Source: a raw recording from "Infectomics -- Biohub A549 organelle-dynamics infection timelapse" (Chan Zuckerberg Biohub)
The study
The archive films live A549 human lung adenocarcinoma cells carrying fluorescent reporters, uninfected or infected with a flavivirus, by light-sheet fluorescence and label-free imaging. With this marker there are 9 uninfected fields (well A1) and 45 dengue fields (wells A2, A3, B1, B2, B3).

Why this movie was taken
It is one field of well B2, dengue virus at MOI 5, from a systematic collection; it was not chosen for what it shows and may be uneventful. Left panel, fluorescence: green = G3BP1, a cytosolic protein that gathers in stress granules; magenta = pAL40, a viral infection reporter. The record does not explain how pAL40 works; from general knowledge, sensors of this kind are anchored in the endoplasmic reticulum and move into the nucleus once cut by the viral protease. Right panel: label-free phase of the same field, one plane. 67 frames, 30 min apart, 5 to 38 h after infection (archive's timing); 0.227 µm per pixel. Fluorescence is a projection that may not span the whole cell depth, at fixed contrast with gamma 0.7; bright parts can saturate. Bleaching, drift and focus are uncorrected. Fields of one well can overlap.

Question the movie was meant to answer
Do the distribution of G3BP1, the infection reporter signal and the cells' appearance change over this period, and if so when and in which cells?

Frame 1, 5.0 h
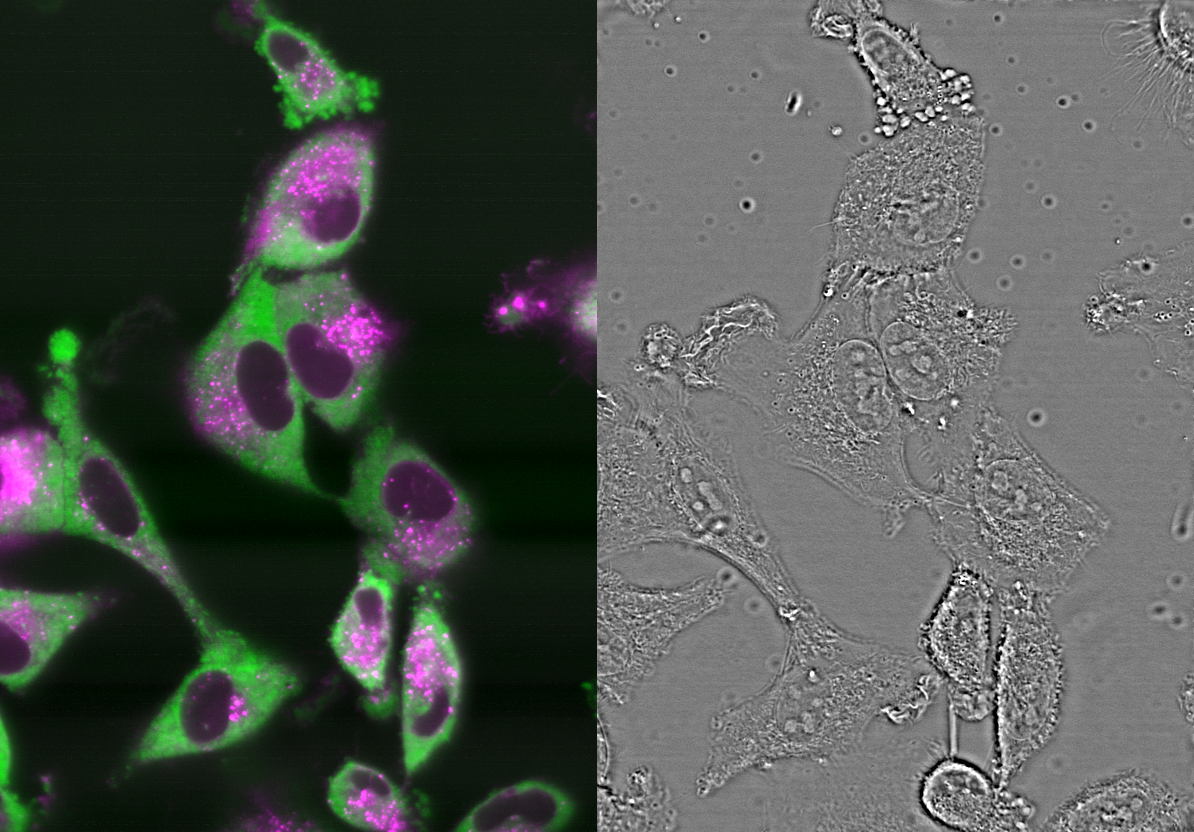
These A549 lung epithelial cells are still early in a possible dengue infection, with neither stress granules nor clear reporter activation. Dengue RNA is translated at the endoplasmic reticulum into one polyprotein, which host proteases and the viral NS2B-NS3 protease cut apart. If pAL40 works as such sensors generally do, cleavage would free it from the ER to enter the nucleus. G3BP1 is an RNA-binding protein that condenses with stalled mRNAs into stress granules when translation initiation is blocked, for instance after PKR senses double-stranded RNA. In other work, flaviviruses often dampen this response, so the film asks which happens here, when, and in which cells.

At 5 h, G3BP1 fills the cytoplasm smoothly and is excluded from the nuclei. pAL40 lies mostly outside the nuclei, as haze and bright perinuclear puncta, and the nuclei stay dim. The puncta precede any nuclear signal, so they are probably reporter held in lysosomes or other vesicles, or aggregates, rather than evidence of infection. Reporter level varies widely between neighbours. Most cells are spread, with intact nuclei and nucleoli, but the uppermost cell carries G3BP1-filled surface blebs and a few are compact or rounded. That could reflect stress, handling or migration; one frame cannot tell, nor show who is infected.

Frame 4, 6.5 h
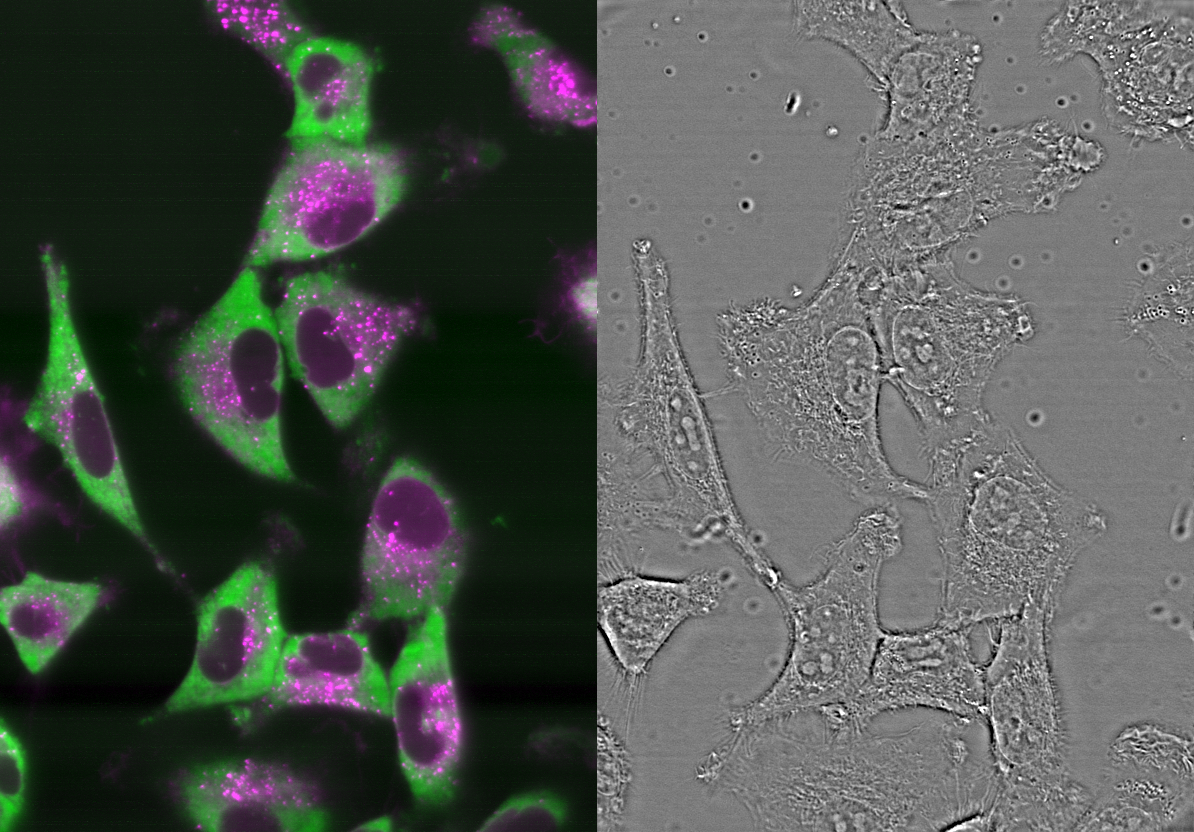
The cells are re-spreading and crawling, with no sign yet of a stress-granule response or clear reporter activation. The uppermost cell loses its blebs within the first half hour and flattens, so its blebbing was reversible rather than death. The compact cell in the lower group sheds its own blebs more gradually and broadens until it bridges its two neighbours. Retracting blebs and spreading edges suggest that the cortex is relaxing and new adhesions are forming, probably as cells settle after handling, division or a bout of migration. The elongated cell meanwhile separates from its left-hand neighbour and draws out a thin tail.

G3BP1 stays smooth throughout, so any viral RNA present has not triggered visible condensation. pAL40 puncta shift around the nuclei, as vesicles would. A few nuclei look slightly brighter, notably in the second cell from the top, but cytoplasmic reporter lying over or under the nucleus could explain this. At this stage little viral protease is expected, so infection remains undecided.

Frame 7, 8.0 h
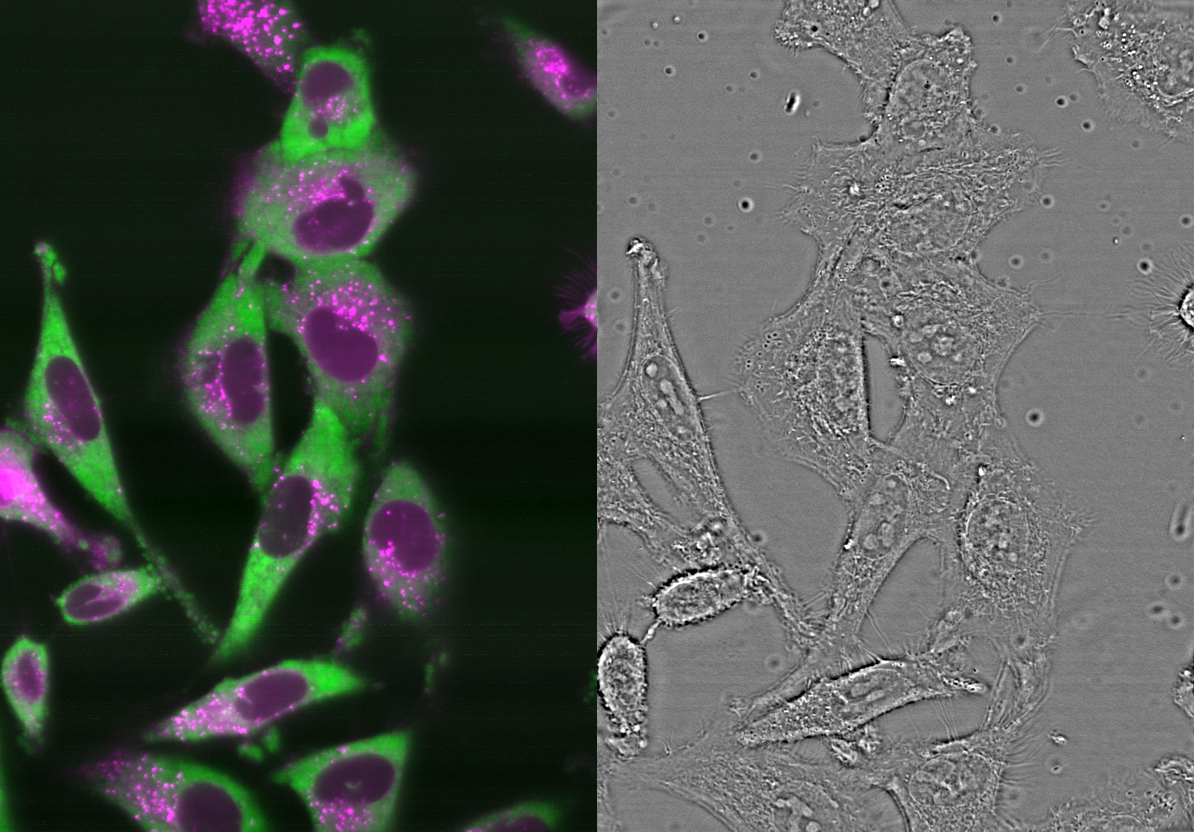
One cell at the left edge divides, showing that at least this cell can still complete the main steps of mitosis. By 7.0 h it has rounded and G3BP1 has entered the nuclear region as pAL40 there fades, suggesting that the nuclear envelope has broken down and the compartments are mixing. Two daughters are present by 7.5 h; by 8.0 h their nuclei again exclude G3BP1, and a thin strand, probably the intercellular bridge, still joins them. pAL40 in the daughter nuclei need not mean protease activity, because uncut reporter could be trapped as the envelopes re-form.

The lower trio separates through migration: its left-hand cell elongates toward the upper group, while the middle cell detaches and polarizes, with pAL40 vesicles gathered on one side of its nucleus. G3BP1 beads along the elongated cell's thin tail probably mark membrane swellings or retraction remnants rather than stress granules. Elsewhere G3BP1 stays smooth and nuclear pAL40 shows no sustained rise, so infection remains undecided.

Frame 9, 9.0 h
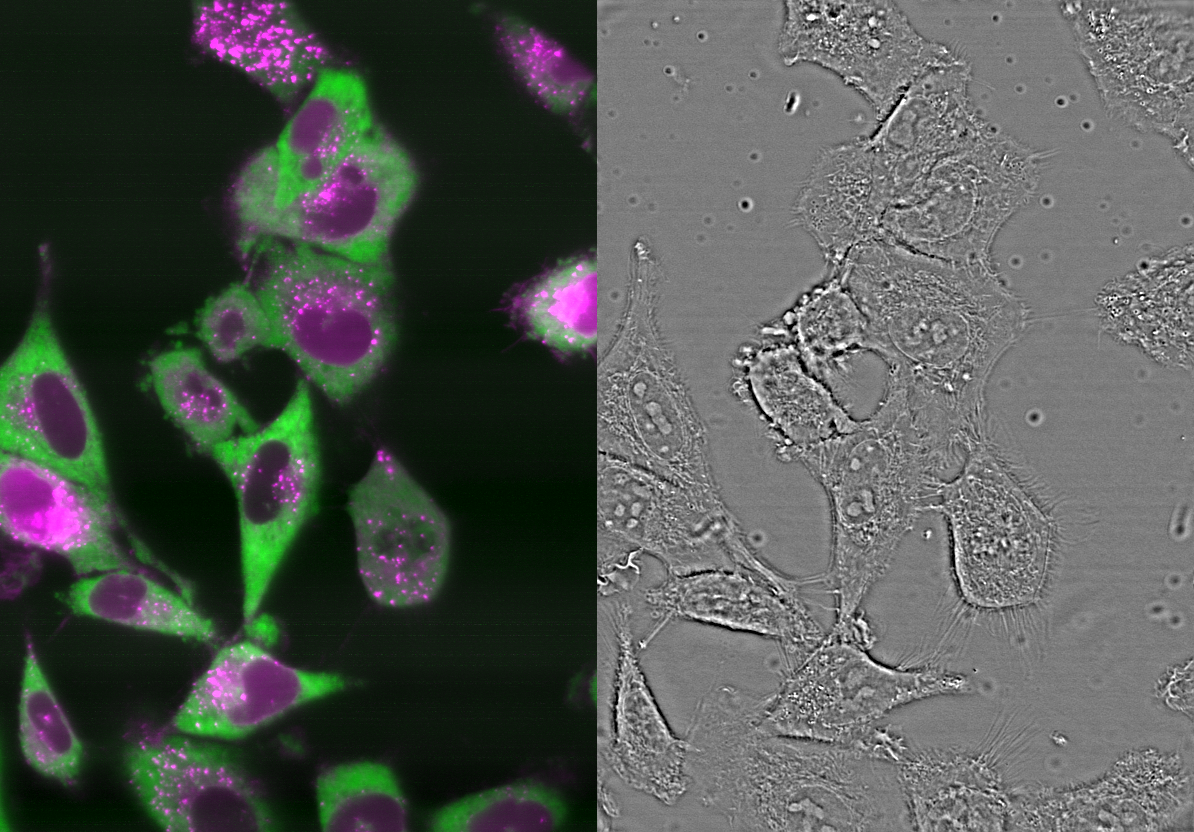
Cell division continues in this field: a second cell completes mitosis and a third appears to enter it, so proliferation is not visibly blocked. The left cell of the upper group rounds by 8.5 h, leaving retraction fibres attached to the substrate, while G3BP1 enters its former nuclear region. By 9.0 h it has become two blebbing daughters, probably still at the stage of cortical relaxation and re-spreading. At 9.0 h the right-hand cell loses its nuclear boundary; G3BP1 fills that area and pAL40 vesicles scatter, consistent with nuclear envelope breakdown. The earlier daughters are elongating and spreading.

That right-hand nucleus held diffuse pAL40 until it opened, which favours a real nuclear pool over the overlying cytoplasm I suggested earlier. Many nuclei now hold a little more pAL40 than at 5 h, but the rise is still too small to separate most of them from uninfected cells. A related ER-anchored reporter began entering nuclei about 8 h after dengue infection (PMC9640912), so first cleavage is plausible here. The strongly labelled left-edge cell now shows a bright nucleus, and a similar cell has moved in at the right edge, but their whole cell bodies are bright, so both remain ambiguous. No stress granules are evident.

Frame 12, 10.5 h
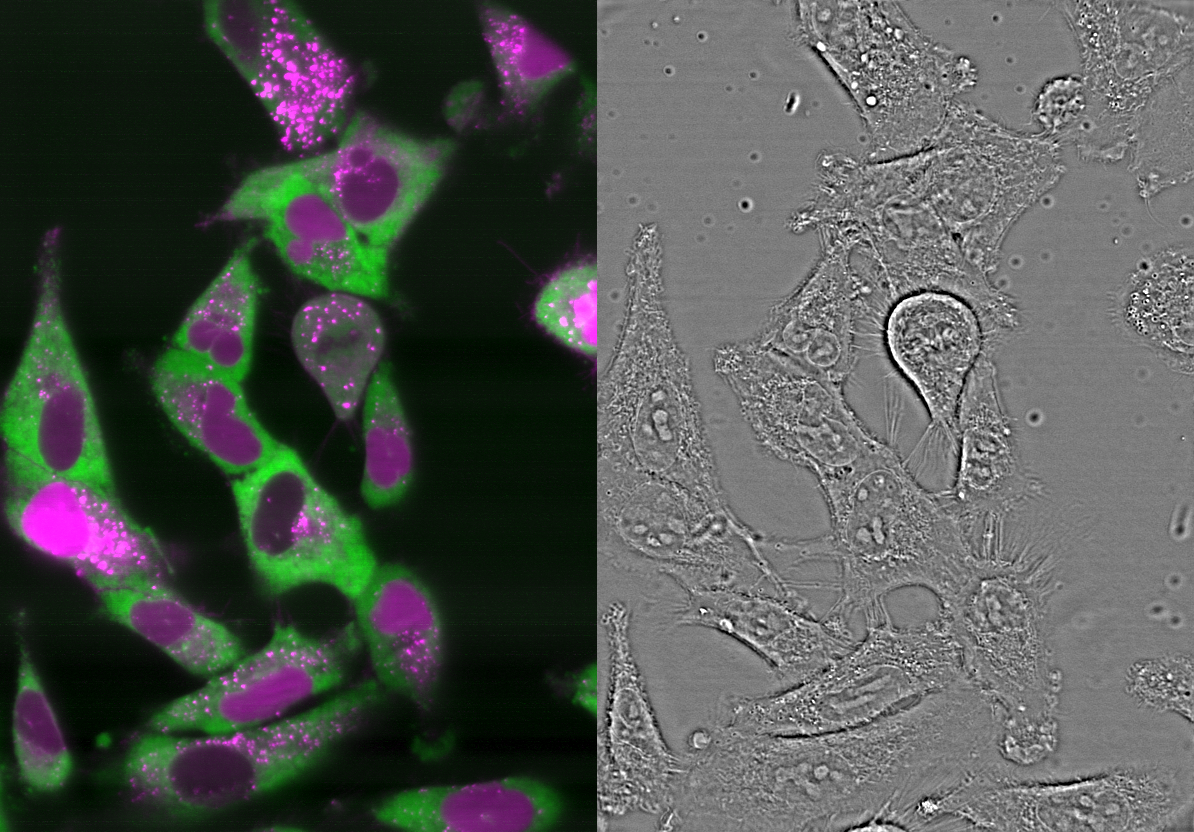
The left-edge cell now gives the clearest sign of reporter activation: its nucleus brightens steadily to saturation while the perinuclear haze resolves into separate pAL40 vesicles. That shift from cytoplasm to nucleus fits protease-released reporter being imported, although high expression and saturation hide how far it goes. The cell at the right edge shows an equally saturated nucleus from about 9 h. The elongated cell in the middle keeps a dim nucleus, but many others are brightening, so activation appears to start cell by cell across the field.

Proliferation continues. The right-hand cell divides by 9.5 h, and its daughters move apart and spread. The large cell below the upper pair is flat with an intact nucleus at 10.0 h, then rounds within half an hour, held by retraction fibres. G3BP1 now fills its interior around a darker band, probably condensed chromosomes.

Nuclear pAL40 rises in both recent daughter pairs after their envelopes re-form, which suggests import and weakens my earlier idea of simple trapping. Division alone is an unlikely cause, because cells dividing in an uninfected field of this experiment end up with dim nuclei. G3BP1 remains smooth, without stress granules, even in the left-edge cell.

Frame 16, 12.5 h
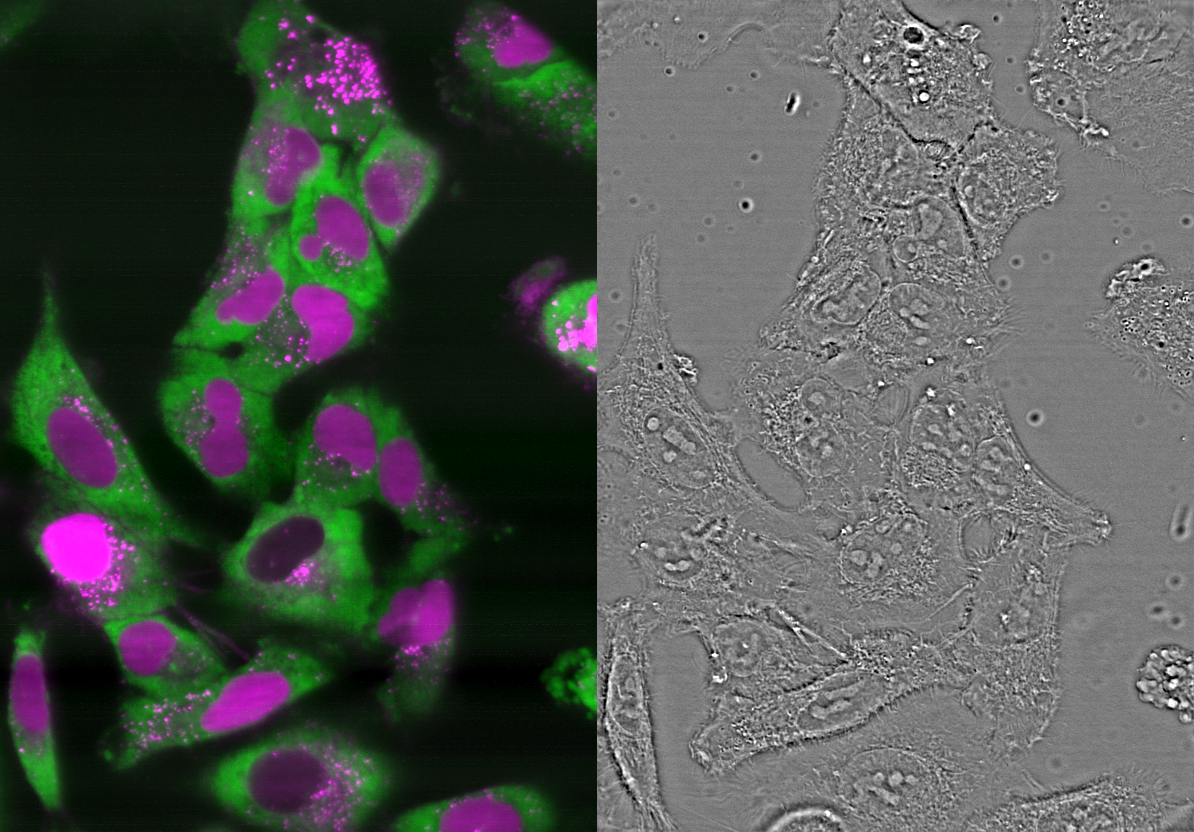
The cells keep cycling while nuclear pAL40 rises in most of them, as spreading viral protease activity would predict. The rounded cell divides by 11.0 h, and its daughters settle among their neighbours with intact nuclei. The right-hand cell of the upper pair contracts and mixes its compartments at 11.0 h, is cleaving at 11.5 h and has two spreading daughters by 12.0 h. Rapid re-spreading argues against general cell damage.

In the left-edge cell, nuclear pAL40 stays saturated while the cytoplasmic haze thins, exposing smooth G3BP1, as continued reporter transfer into the nucleus would predict. Nuclear pAL40 also rises in the left elongated cell, nearly doubling between 11.0 and 12.5 h, and in the spindle-shaped cell below. Neither divides here, so division alone cannot explain it. Slow build-up of uncut reporter is also unlikely, because nuclei in uninfected fields of this experiment stay dim over the same hours. The central cell's nucleus remains dim, so cells differ in when they start.

At the lower right edge, a cell carries many G3BP1-filled blebs; whether it is dying or blebbing reversibly is unclear. No stress granules are evident.

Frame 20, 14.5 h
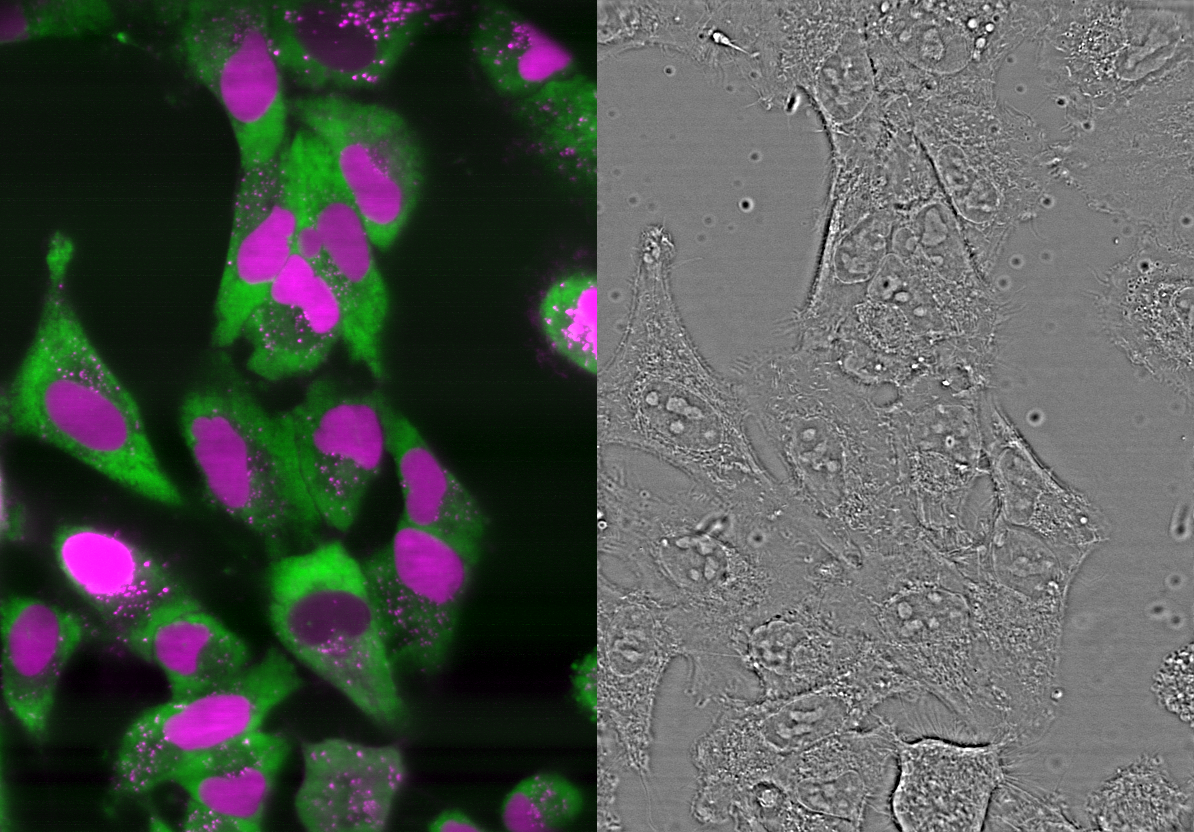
Reporter is gathering in more nuclei without a stress-granule response. Nuclear pAL40 rises gradually in the upper group, most clearly in its two lower cells, in the spindle-shaped cell and in the left elongated cell. At MOI 5, protease activity in many cells is plausible, and uninfected fields of this experiment show no such rise, which argues against build-up of baseline reporter. The central and uppermost cells' nuclei remain dim, so activation is not synchronous. In the left-edge cell, nuclear pAL40 stays saturated and its cytoplasmic G3BP1 becomes faint without granules, probably because the cytoplasm is thinning, though loss of protein is possible.

Cycling continues. A cell at the lower border rounds at 13.0 h and has two daughters with re-formed nuclei by 14.0 h. The large lower cell has an intact, dim nucleus at 14.0 h, then contracts by 14.5 h, leaving retraction fibres as G3BP1 and pAL40 mix, consistent with mitotic entry. Below the upper group, a dumbbell-shaped nucleus straightens into an oval as its cell spreads. The central cell polarizes, drawing a thin extension downward. The lower-right cell stays blebbed throughout, now favouring dying over quick reversible blebbing.

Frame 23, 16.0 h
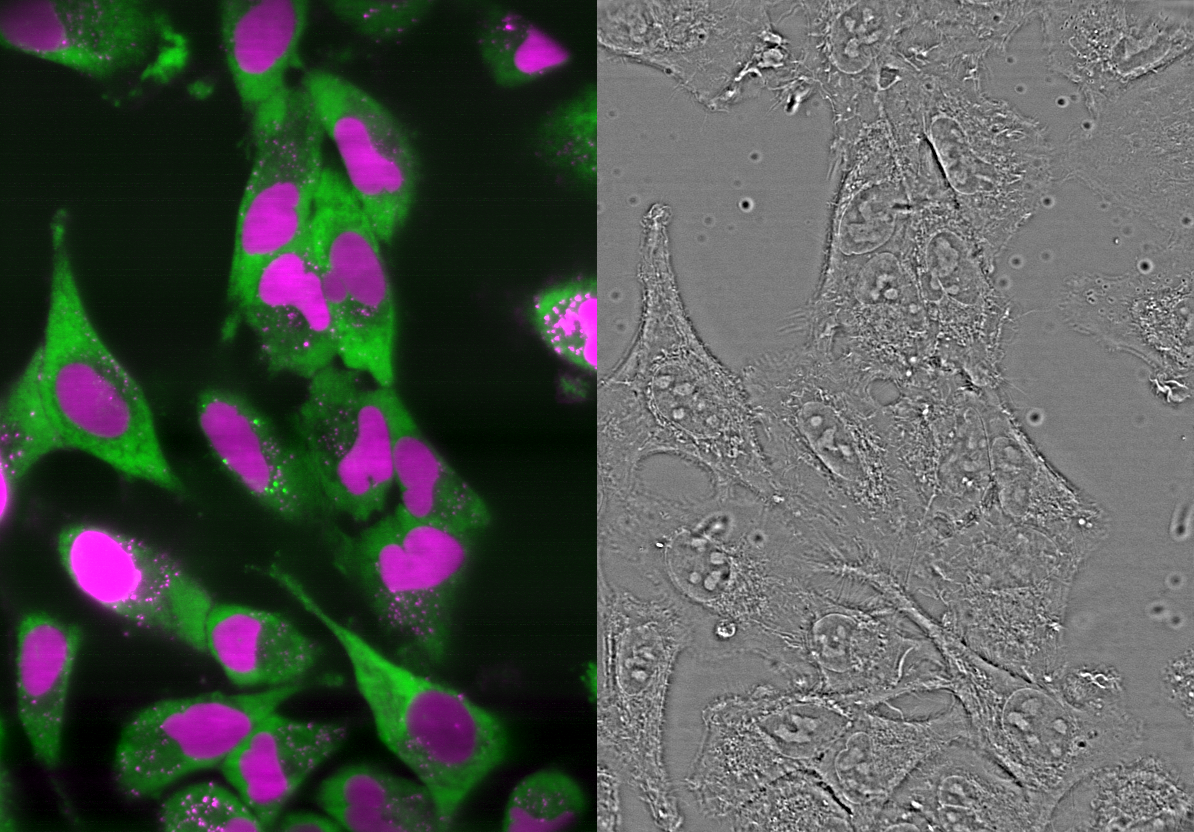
The first likely stress granules now form, in one flat cell just below the upper group. G3BP1 is smooth there at 14.5 h, condenses by 15.0 h into a few sharp cytoplasmic foci around the nucleus and near the neighbour's border, and remains in shifting foci through 16.0 h. They are separate from the pAL40 vesicles, which argues against channel overlap. PKR sensing viral double-stranded RNA could stall translation and drive this, but another stress could too. That cell's nuclear pAL40 is only moderate, whereas the saturated left cell shows no granules. Granule assembly therefore does not simply follow reporter level, perhaps because virus suppresses it in some cells, as Zika virus does with arsenite-induced granules (PMC6613768).

The central cell now joins the reporter response, later than its neighbours: its nucleus, flat and dim until about 13.5 h, roughly doubles its pAL40 between 14.5 and 15.5 h as it migrates downward, trailing a long retracting tail. It has not divided, so new cleavage is the likely cause. The contracted lower cell rounds fully by 15.0 h; by 15.5 h re-formed nuclei occupy that place, consistent with completed division. At the left border, a second cell with a very bright nucleus begins to enter the field.

